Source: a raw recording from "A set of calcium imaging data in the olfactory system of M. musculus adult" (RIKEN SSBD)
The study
In vivo two-photon GCaMP imaging at several stages of the adult mouse olfactory system (sensory neuron cell bodies, their axon terminals in glomeruli, mitral/tufted cells). The collection was made to compare activity during nasal airflow (natural breathing, artificial sniffing or continuous flow) and during odors at several dilutions.

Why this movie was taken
It is one odor trial of many, nonanone 1:100 (dilution inferred from the file name), in a living tracheotomized mouse. GCaMP3 (brighter when calcium rises) is imaged in the olfactory bulb, in mitral/tufted cells, inferred to be their dendrites in glomeruli. Artificial sniffing, inferred, one cycle per 0.6 s. Both panels show the same 509 x 509 µm field. Left: fluorescence in gray. Right: dF/F against the 48-53 s mean, blurred; black no change, red to yellow to white increase, blue to cyan decrease. 88 frames, 0.429 s apart, 3-frame running mean, covering 39.9-77.3 s of an 81 s recording. Stimulus times are not recorded; onset near 55 s is inferred from signal timing in sampled trials of this series. No motion or bleaching correction; single sniffs are not resolved, and flicker or banding may be aliasing.

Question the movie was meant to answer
Does fluorescence change around the inferred odor time, and if so where, in which direction and with what time course?

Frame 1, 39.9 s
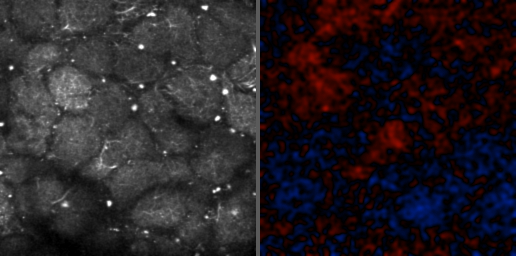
The mitral and tufted cells, the bulb's output neurons, are at rest before the odor, with only weak fluctuations in calcium. Their apical dendrites probably make up the rounded, tightly packed neuropil territories here, each roughly 60-110 µm across and so the size of a glomerulus. Fine bright processes run within and between some of them, and dark seams, probably cell-body rims and vessel shadows, separate them. The small, very bright spots could be strongly labelled or autofluorescent material; their identity is unclear.

In the mouse bulb generally, each glomerulus collects axons from sensory neurons sharing one odorant receptor. Those axons release glutamate onto the tufts, while local interneurons inhibit the axon terminals and the tufts. GCaMP3 therefore reports the balance of excitation and inhibition in each channel. Nonanone should drive the glomeruli whose receptors bind it and may suppress others; airflow alone can also drive sensory neurons mechanically.

Resting brightness already differs between glomeruli, partly through GCaMP3 expression. The brightest one, though, is more than a quarter dimmer at rest in two other trials of this field, so part of its brightness is probably a passing high-calcium state. Relative to the later baseline, one central glomerulus and a neighbouring group are slightly higher, while broad areas are slightly lower. These faint differences may be sniff-driven or spontaneous activity, but the broad banding could be sniff aliasing, so none yet indicates an odor response.

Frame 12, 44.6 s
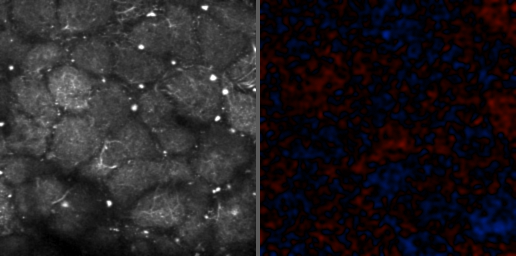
The mitral and tufted cells remain at rest, with no sustained or field-wide calcium change that would suggest odor drive. Instead, small fluctuations come and go in different glomeruli. The brightest glomerulus and its neighbours start slightly above the later baseline, stay raised to about 41.6 s, then mostly subside, with a small rebound. The central glomerulus fades and weakly returns, while one near the lower corner goes from below baseline to above and back below.

Several of these patches fill glomerulus-sized territories, and some stop sharply at their borders. This makes shared dendritic activity within a channel more plausible than pure scan banding. In other work, sister mitral and tufted cells are synchronised within a glomerulus by electrical coupling and glutamate spillover, so weak airflow-driven or spontaneous input could probably move a whole tuft together. Sniff aliasing could still set the second-scale timing, and the slower subsidence could include drift.

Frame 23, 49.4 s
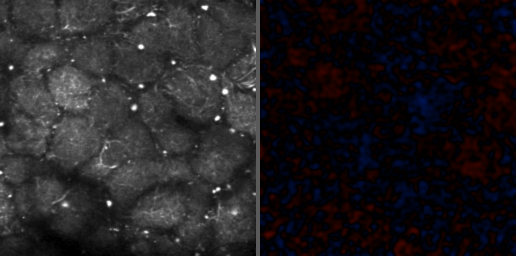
The mitral and tufted cells are still at rest, and each glomerular channel drifts on its own schedule. The fibre-rich glomerulus low in the field brightens from about 45.5 s, peaks near 46.8 s and is back near baseline by 47.6 s, while a neighbouring pair near the top dips and recovers over about the same period. Both changes roughly fill glomerular territories, so the tufts probably gain or lose calcium as units under weak airflow-driven or spontaneous input.

The opposite signs could mean that local interneurons restrain one channel while another is excited, but distant glomeruli fluctuating independently would look the same. Sniff aliasing also remains possible, especially for the broad split at 48.5 s, with slightly low values above and high below. A glomerulus at the side margin stays faintly raised through most of the interval.

By 49.4 s the changes are weaker, partly because this moment falls inside the reference window. Nothing yet resembles an odor response.

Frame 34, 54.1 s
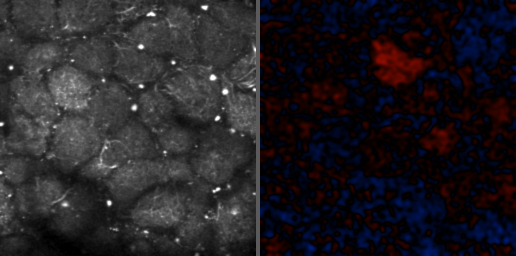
One glomerular channel now breaks from the resting pattern: the mitral and tufted tufts of a dim upper-central glomerulus gain calcium together. The territory was slightly below baseline at 50.2 s, is faintly raised by 52.4 s and stands near 14% from 53.2 to 53.7 s, then about 12% at 54.1 s. That flat top of three frames is largely what the running mean makes of one brief surge near 53.6 s, so the event is short rather than sustained. It fills the territory and stops at the glomerular border, which argues against scan banding. A shared burst within the tuft, from airflow-driven or spontaneous input spread by dendritic coupling, is the likeliest cause.

By 54.1 s a smaller glomerulus lower down is also faintly raised. Weak decreases elsewhere, including broad patches low in the field, are too variable to call inhibition.

The rise precedes the inferred 55 s onset by more than frame averaging explains. Two repeat trials of the same field show no comparable rise in this channel at 53-54 s, so early odor arrival is unlikely. The rise also overlaps the reference window, so dF/F slightly understates it.

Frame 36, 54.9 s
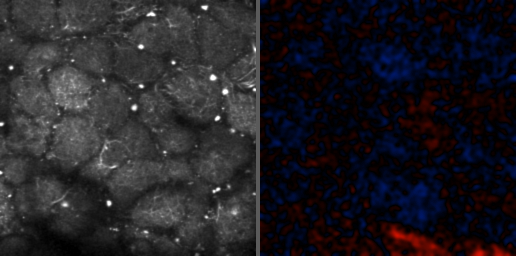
The upper-central glomerular channel loses its calcium signal: its mitral and tufted dendrites fall from clearly raised at 54.1 s to baseline by 54.5 s and about 6% below it by 54.9 s. Its brief event therefore ended before any wider response began, which fits airflow-driven or spontaneous input. The later dip could reflect local inhibition or simply the raised reference.

The smaller glomerulus below it weakens but stays faintly raised. Meanwhile, dendrites at the lower margin of the field gain calcium between 54.5 and 54.9 s, from near baseline to about 10%, in two adjoining patches. The sloping upper border of the larger patch follows the edge of the neuropil rather than a scan line, so a glomerular response is probable. These are the last lines read in each frame, so nonanone drive probably began while the frame was being scanned, rather than reaching these glomeruli first. A repeat trial supports this: there the first faint rise appears together in all responders from mid-field downward, while lines above still rest. The fibre-rich neighbour is slightly low, as before, so new lateral inhibition is not shown.

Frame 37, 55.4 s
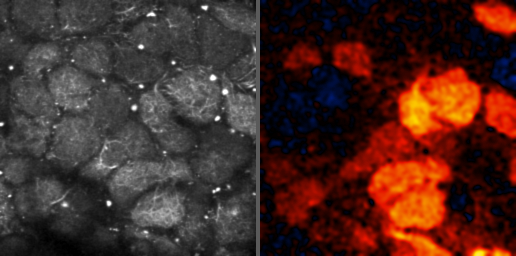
The mitral and tufted cells now respond to what is almost certainly nonanone. Within one frame their dendrites gain calcium in many glomeruli, strongest in the small glomerulus that was faintly raised before and its larger fibre-rich neighbour. The fibre-rich glomerulus low in the field and the one above it also rise sharply, as do others at the field's edges, and their fine dendrites brighten in the raw image. The rises fill whole territories and stop at their borders, while adjacent glomeruli barely change, so receptor-specific sensory input is probably driving each tuft as a unit. Two repeat trials recruit the same glomeruli within about one frame of this time, which ties the pattern to the stimulus.

The brightest resting glomerulus dips slightly, but the change is no larger than earlier fluctuations and does not recur in the repeats, so lateral inhibition there is not supported. The upper-central glomerulus is still near baseline.

The lower margin stays raised, making tissue movement there less likely, and its head start is best explained by later line scanning within a frame. Averaging probably still understates the rise.

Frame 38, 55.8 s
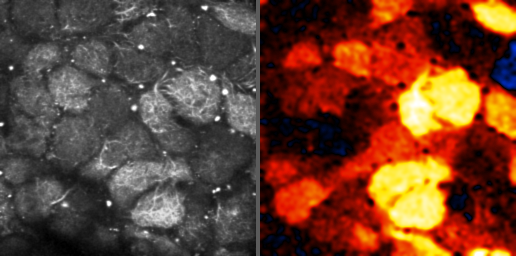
The mitral and tufted cells deepen their nonanone response, and more glomerular channels join. Dendritic calcium climbs steeply in the small glomerulus, its fibre-rich neighbour and the low fibre-rich pair. Their places in the response stay fixed while amplitude grows, as expected if the same sensory axons keep driving them. GCaMP3's slow kinetics and the frame averaging could stretch a faster rise into this ramp.

Weaker tufts follow: a lower side glomerulus strengthens, and the dim upper-central territory goes from near baseline to about 29%. This channel therefore does respond to nonanone, although its brief event before the odor was separate. Its lag behind an adjoining glomerulus on the same scan lines probably reflects weaker or later input.

The brightest resting glomerulus reverses from its dip to a slight rise, so lateral inhibition there loses support. A glomerulus at the side margin instead falls to about 8% below baseline between rising neighbours. It falls at onset in both repeat trials too, so it is probably suppressed by the odor, either through local inhibition or through reduced drive from its own sensory axons.

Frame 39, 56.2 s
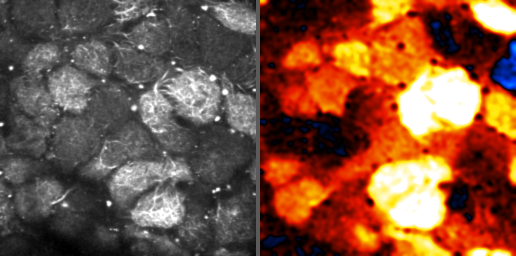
The nonanone response is still growing in the mitral and tufted cells, both in the strong channels and by recruiting weaker ones. The brightest resting glomerulus goes from a faint to a clear rise with sharp borders, so its earlier dip was not lasting inhibition. The dim upper-central tuft and its neighbours also strengthen. These glomeruli probably receive weaker input from lower-affinity receptors, although slow GCaMP3 summing over sniffs could produce the same ramp. The strongest two pairs now reach the top of the dF/F display, but their raw fluorescence shows them still climbing; the small glomerulus has roughly tripled or more over rest.

The lower-margin tufts, among the first to be seen rising, also keep climbing, the larger patch from about 72 to 86%. No channel yet shows adaptation.

Two adjoining dim glomeruli remain near or below baseline beside responders, so the drive is still selective. One rises only on the side facing the strongest pair, perhaps from its stray light. The side-margin glomerulus falls to about 16% below baseline, strengthening the case for suppression.

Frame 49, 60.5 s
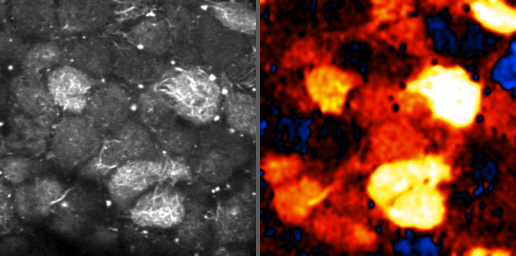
The mitral and tufted cells turn a broad onset response into a narrower, longer-lasting one, because glomerular channels decay at different rates. The dim upper-central tuft falls from about 57.1 s and its neighbour follows, near baseline by 59.2 s. The small glomerulus peaks at 56.2-56.7 s in raw fluorescence and falls from 57.1 s, to about 40% above rest by 60.5 s, while its fibre-rich neighbour peaks only near 58 s and stays beyond the display range. The low pair declines gently, and the brightest resting glomerulus peaks near 80% around 57.5 s and slips to about 64%.

Fading odor or bleaching alone would not easily explain a strong responder declining before a weaker one. Receptor adaptation, differing odor-receptor kinetics and local GABA-mediated inhibition are likelier, but these data cannot separate them. The same channels decline in the same order in two repeat trials, so these time courses belong to the channels rather than to chance.

The larger lower-margin patch falls from its 56.2 s peak to below baseline by about 59 s. The side-margin glomerulus holds near 19% below baseline, making sustained suppression probable. The dim tuft between the brightest resting and small glomeruli slowly rises as the latter fades, which weakens a stray-light explanation.

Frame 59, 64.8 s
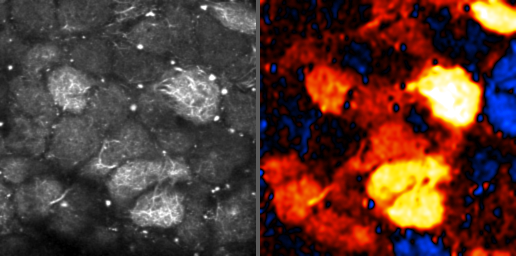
The mitral and tufted cells are losing the nonanone response at channel-specific rates, and one channel switches from excitation to apparent suppression. The glomerulus at the side margin, beside the fibre-rich responder, is still raised at 60.5 s. It reaches baseline by about 62 s and is about 23% below it by 64.8 s, joining the already low glomerulus above it. Its tuft also dims in raw fluorescence and the decrease stops at its borders, making bleaching alone unlikely; the tissue shifts sideways by only about 2 µm. The same switch recurs in both repeat trials, so it belongs to the odor response. Delayed GABA-mediated inhibition, or lost airflow-driven input after receptor adaptation, could explain it.

The small responder fades to about 10% above rest, with its lower part slightly negative. The fibre-rich glomerulus only begins to re-enter the display range, while the brightest resting glomerulus fades gradually. The low pair also declines, but with a ripple of about 1.5 s, the beat expected when 0.6 s sniffs are sampled every 0.43 s. The ripple is far stronger than before odor, so sniff-locked sensory drive probably continues. Adaptation is therefore likelier than fading odor; in other work mitral-cell responses roughly halved within 15 s of steady odor [PMC5719977].

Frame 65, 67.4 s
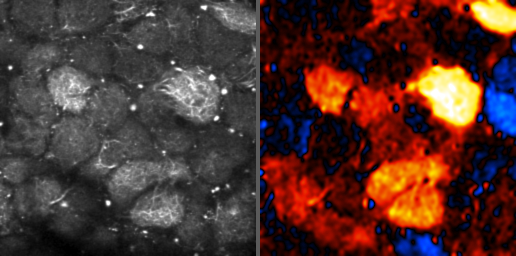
The mitral and tufted cells hold most of their nonanone response until 67.0 s, with the sniff-paced ripple in the low pair still present, then several channels lose calcium together by 67.4 s. The low pair drops most clearly, along with the glomerulus just above it and the lower side glomerulus. Their fibres stay in place in raw fluorescence, making tissue movement unlikely. Such a shared step, after seconds of near-plateau, probably marks the end of odor drive. If so, nonanone was still present during the earlier channel-specific declines, which favours adaptation or inhibition over fading odor there.

The fibre-rich responder and the upper-corner responder show little matching fall. Later line scanning probably makes lower glomeruli show offset first here, because in a repeat trial these upper responders start to fall in the same frame as the low pair. The brightest resting glomerulus and its dim neighbour turn upward instead, the latter from about 25 to 31% in one frame, as though an inhibition were lifting.

The lower side-margin glomerulus sinks slightly further while the one above begins to recover, so their suppression follows separate time courses.

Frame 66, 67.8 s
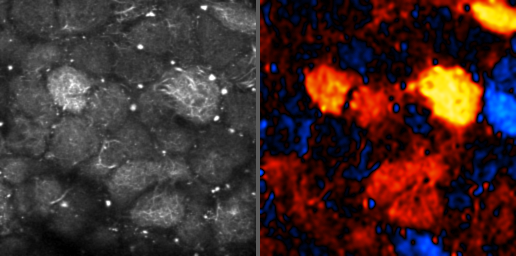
The mitral and tufted cells continue to lose odor-driven calcium, and the offset now reaches channels that held out at 67.4 s. The low fibre-rich pair falls steeply again to a weak rise, and the lower side glomerulus nears baseline. The fibre-rich responder and the responder at the upper corner drop by about a third, so the fall is no longer confined to lower glomeruli. This strengthens the end of nonanone drive as the cause, with the slight lag fitting line scanning. GCaMP3 decay and frame averaging probably stretch an abrupt loss of input across these frames.

The brightest resting glomerulus keeps rising slightly, to about 50%, and its dim neighbour holds its gain, although they lie level with the falling fibre-rich responder. Scan timing therefore cannot explain their difference. A rise as the drive ends fits release from inhibition better than slow odor unbinding, which should only decay.

The lower side-margin glomerulus and the lower-margin patch stay low, so their suppression outlasts the excitation so far. The upper side-margin glomerulus is only about 10% below baseline, less than during the odor. Weak dips in dim tufts above the low pair are no larger than resting fluctuations.

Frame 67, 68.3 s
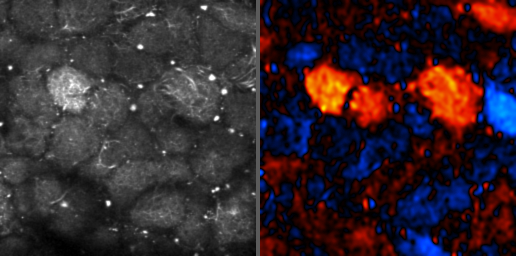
The mitral and tufted cells lose most of their remaining nonanone response, now strongly in the fibre-rich responder and the upper-corner glomerulus. Both dim within one frame, and the fibre-rich tuft fades in raw fluorescence with its fibres in place. Withdrawn sensory drive remains the best explanation, since three-frame averaging and GCaMP3 decay would spread a sudden loss over about this time.

The low pair nearly completes its decline: the upper tuft reaches about baseline and the lower one about 10% below. The dim tuft above them, raised by roughly 35% during the odor, sinks slightly below baseline. A weak former responder bordering the brightest resting glomerulus drops faster, from baseline to about 14% below in one frame. Lingering GABA-mediated inhibition could outlast the excitation and produce these dips.

The brightest resting glomerulus instead reaches a second peak, near 54% after about 40% at 66.1 s, and its dim neighbour peaks with it. Both repeat trials show this rise at offset, so release from inhibition, or another offset response, is likelier than slow odor unbinding. The upper side-margin glomerulus returns nearly to baseline, so its suppression ends with the odor, while the lower one stays suppressed.

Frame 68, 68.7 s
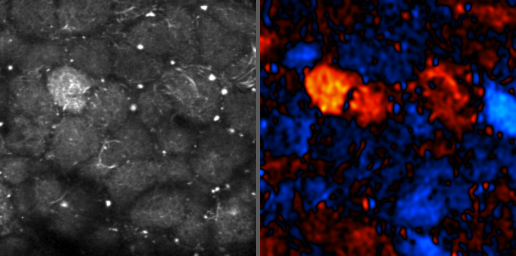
The mitral and tufted cells have almost completed the shutdown of the nonanone response in all but one pair of channels. The fibre-rich responder falls from a clear to a faint rise in one frame, and the upper-corner glomerulus nears baseline. What remains in the fibre-rich tuft follows its thick curved processes, which were already highest at 68.3 s. Thicker dendrites probably clear calcium more slowly, though in-focus fibres are also less diluted by surrounding neuropil.

The low pair overshoots its decline: the upper tuft now slips below baseline and the lower one sinks to about 20% below. The weak former responder beside the brightest resting glomerulus reaches a similar depth. These undershoots are strongest within former responders and recur in two repeat trials, so bleaching alone is an unlikely cause. Lingering GABA-mediated inhibition, or airflow drive lost to adapted receptors, fits better.

The brightest resting glomerulus stays near its offset peak and its neighbour begins to fall, both still raised by more than indicator decay should allow. The upper side-margin glomerulus is back at baseline, whereas the lower one remains suppressed.

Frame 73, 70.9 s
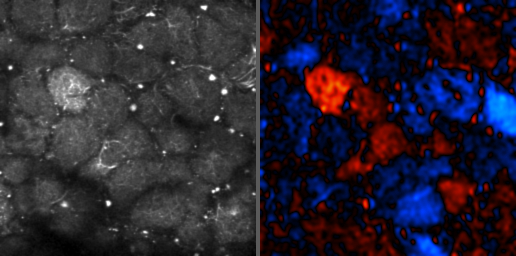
The mitral and tufted cells move from shutdown into an after-phase, in which some strongly driven channels undershoot while others regain calcium. The fibre-rich responder crosses baseline between 69.1 and 69.6 s, with its curved processes last to fade, and is negative across most of its territory by 70.4 s. It joins the low fibre-rich glomerulus and the weak former responder beside the brightest resting one, which strengthens the case for lingering GABA-mediated inhibition, afterhyperpolarisation or adapted sensory input over bleaching.

The brightest resting glomerulus now declines steadily from its offset peak, and its neighbour fades faster. The upper side-margin glomerulus rises slightly above baseline as its suppression ends, while the lower one stays strongly suppressed.

From about 69.6 s, the central glomerulus beside the bright curved process gains calcium, as does a small one next to the undershooting low glomerulus; both reach about 15% by 70.9 s. The central one was an odor responder that had just dipped; the small one barely responded to odor and dipped about 13% at offset. Both repeat trials show the same dip and recovery, so these are probably rebounds tied to odor offset rather than resumed resting fluctuations.

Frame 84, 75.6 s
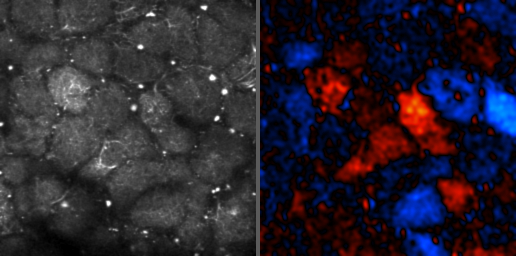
The mitral and tufted cells reactivate one former nonanone channel several seconds after the probable odor offset. The small responder's tuft, slightly below baseline at 70.9 s, reaches it around 73.4 s, gains calcium in a few inner patches by 73.9 s and across its territory by 75.6 s. A process leaving its top also brightens, so the signal probably extends into an apical dendrite. The glomerulus just below strengthens too.

Returning odor is unlikely because the fibre-rich responder, which nonanone strongly drove, stays negative alongside. That contrast also argues against movement or a field-wide artefact. The same tuft reactivates in two repeat trials of this field, starting one to two seconds earlier, so a spontaneous burst is unlikely. A delayed rebound set off by odor offset fits best, whether by release from inhibition or by recovering airflow-driven input, amplified by glutamate spillover and electrical coupling within the tuft. In other work mouse bulb glomeruli also show odor-specific activity for many seconds after odor ends [PMC13066794].

The central glomerulus and the small one beside the low responder hold their gains. Undershoot and lower side-margin suppression persist, while the brightest resting glomerulus keeps fading slowly.

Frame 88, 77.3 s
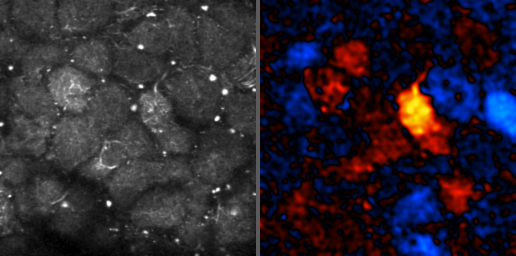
The mitral and tufted cells of the small former responder keep reactivating, about 20 s after the probable nonanone onset. Their calcium climbs slowly to 76.4 s and fastest by 77.3 s, filling the tuft and its upper process. That process also stands out in raw fluorescence while nearby landmarks stay put, so a focus shift is unlikely. Calcium in what is probably an apical dendrite suggests spikes as well as local synaptic input, with repeated bursts summing in GCaMP3.

The dim glomerulus above the brightest resting one brightens progressively too, to about 18%, whereas the central one slips to about 10%. In two repeat trials the small tuft and its process are active over these same seconds, and the central one stays raised. This late pattern therefore follows odor offset reproducibly, as a rebound would, rather than arising from chance bursts; differing channel timing still argues against returning odor.

The low glomerulus's undershoot shrinks slightly by 77.3 s and the fibre-rich responder's holds near 11%, less than at about 74 s. Both repeat trials begin with these glomeruli near the same resting fluorescence, so the deficits are not bleaching. The lower side-margin glomerulus stays strongly suppressed, so the network has not returned to its pre-odor state when the movie ends.

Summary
Mitral and tufted cells gather receptor-specific sensory input in glomeruli, where inhibitory interneurons shape their output; GCaMP3 reports the resulting dendritic calcium. From 39.9 to about 54.5 s, single glomeruli fluctuated weakly and independently. Lower-margin tufts rose by 54.9 s, probably only because their lines are scanned last, and many channels rose abruptly at 55.4 s, almost certainly driven by nonanone. Weaker channels joined until about 57 s, after which the response narrowed: the small responder fell from 57.1 s to about 10% above rest by 64.8 s, while its fibre-rich neighbour and the low fibre-rich pair stayed active. Side-margin glomeruli lost calcium, the lower one only after an initial rise.

Between 67.0 and 68.7 s most excitation collapsed, probably because odor ended. The upper side-margin glomerulus recovered to baseline, while the brightest resting glomerulus and its dim neighbour rose briefly and then faded. The fibre-rich responder, the low glomerulus and a weak responder beside the brightest one undershot. The small responder then reactivated from about 73 s to the end at 77.3 s. Two repeat trials of the same field reproduce this sequence. Adaptation, GABA-mediated inhibition and rebound could produce it, but were not measured.

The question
Fluorescence clearly changes around the inferred odor time, in this trial and in two repeats. Increases are confined to particular glomeruli, begin at 54.9-55.4 s, strengthen through 56.2 s and persist in the strongest channels until about 67 s (60.5 s frame). Most fall by 68.7 s. Decreases are fewer: the upper side-margin glomerulus is about 16-19% below baseline for most of the odor and recovers by 68.7 s, whereas the lower side-margin and lower-margin territories are still low at 77.3 s.

Cause is only partly answered. Without stimulus times or an airflow-only trial, nonanone's role is inferred, and adaptation cannot be separated from inhibition. The dF/F display clips the strongest peaks, though raw fluorescence shows the small responder peaking before its fibre-rich neighbour. Single sniffs are unresolved, but a 1.5 s ripple in the low pair matches aliased sniffing and suggests that sniff-locked drive lasted to about 67 s.

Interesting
1. The small responder reactivates several seconds after probable offset, filling its tuft and an upper process by 77.3 s while the fibre-rich neighbour stays low. Both repeats show it within two seconds of the same time, so I am confident that it follows odor offset. Whether inhibition, airflow or cortical feedback sets the delay is unknown. Varying odor duration, with blank trials, would test it.

2. The lower side-margin glomerulus switches from a rise (60.5 s) to suppression that outlasts odor (68.3, 77.3 s). The switch repeats, and its resting fluorescence is similar in all three trials, so bleaching or drift is unlikely. Delayed inhibition and adapted airflow drive remain. Imaging its sensory terminals, with and without GABA receptor blockers and airflow, would help.

3. The brightest resting glomerulus and its dim neighbour rise while other responders collapse (68.3 s), again in all three trials. Release from inhibition explains a rise better than slow odor unbinding; I am moderately confident. Recording terminals and tufts together, with timed odor pulses of several lengths, would distinguish them.

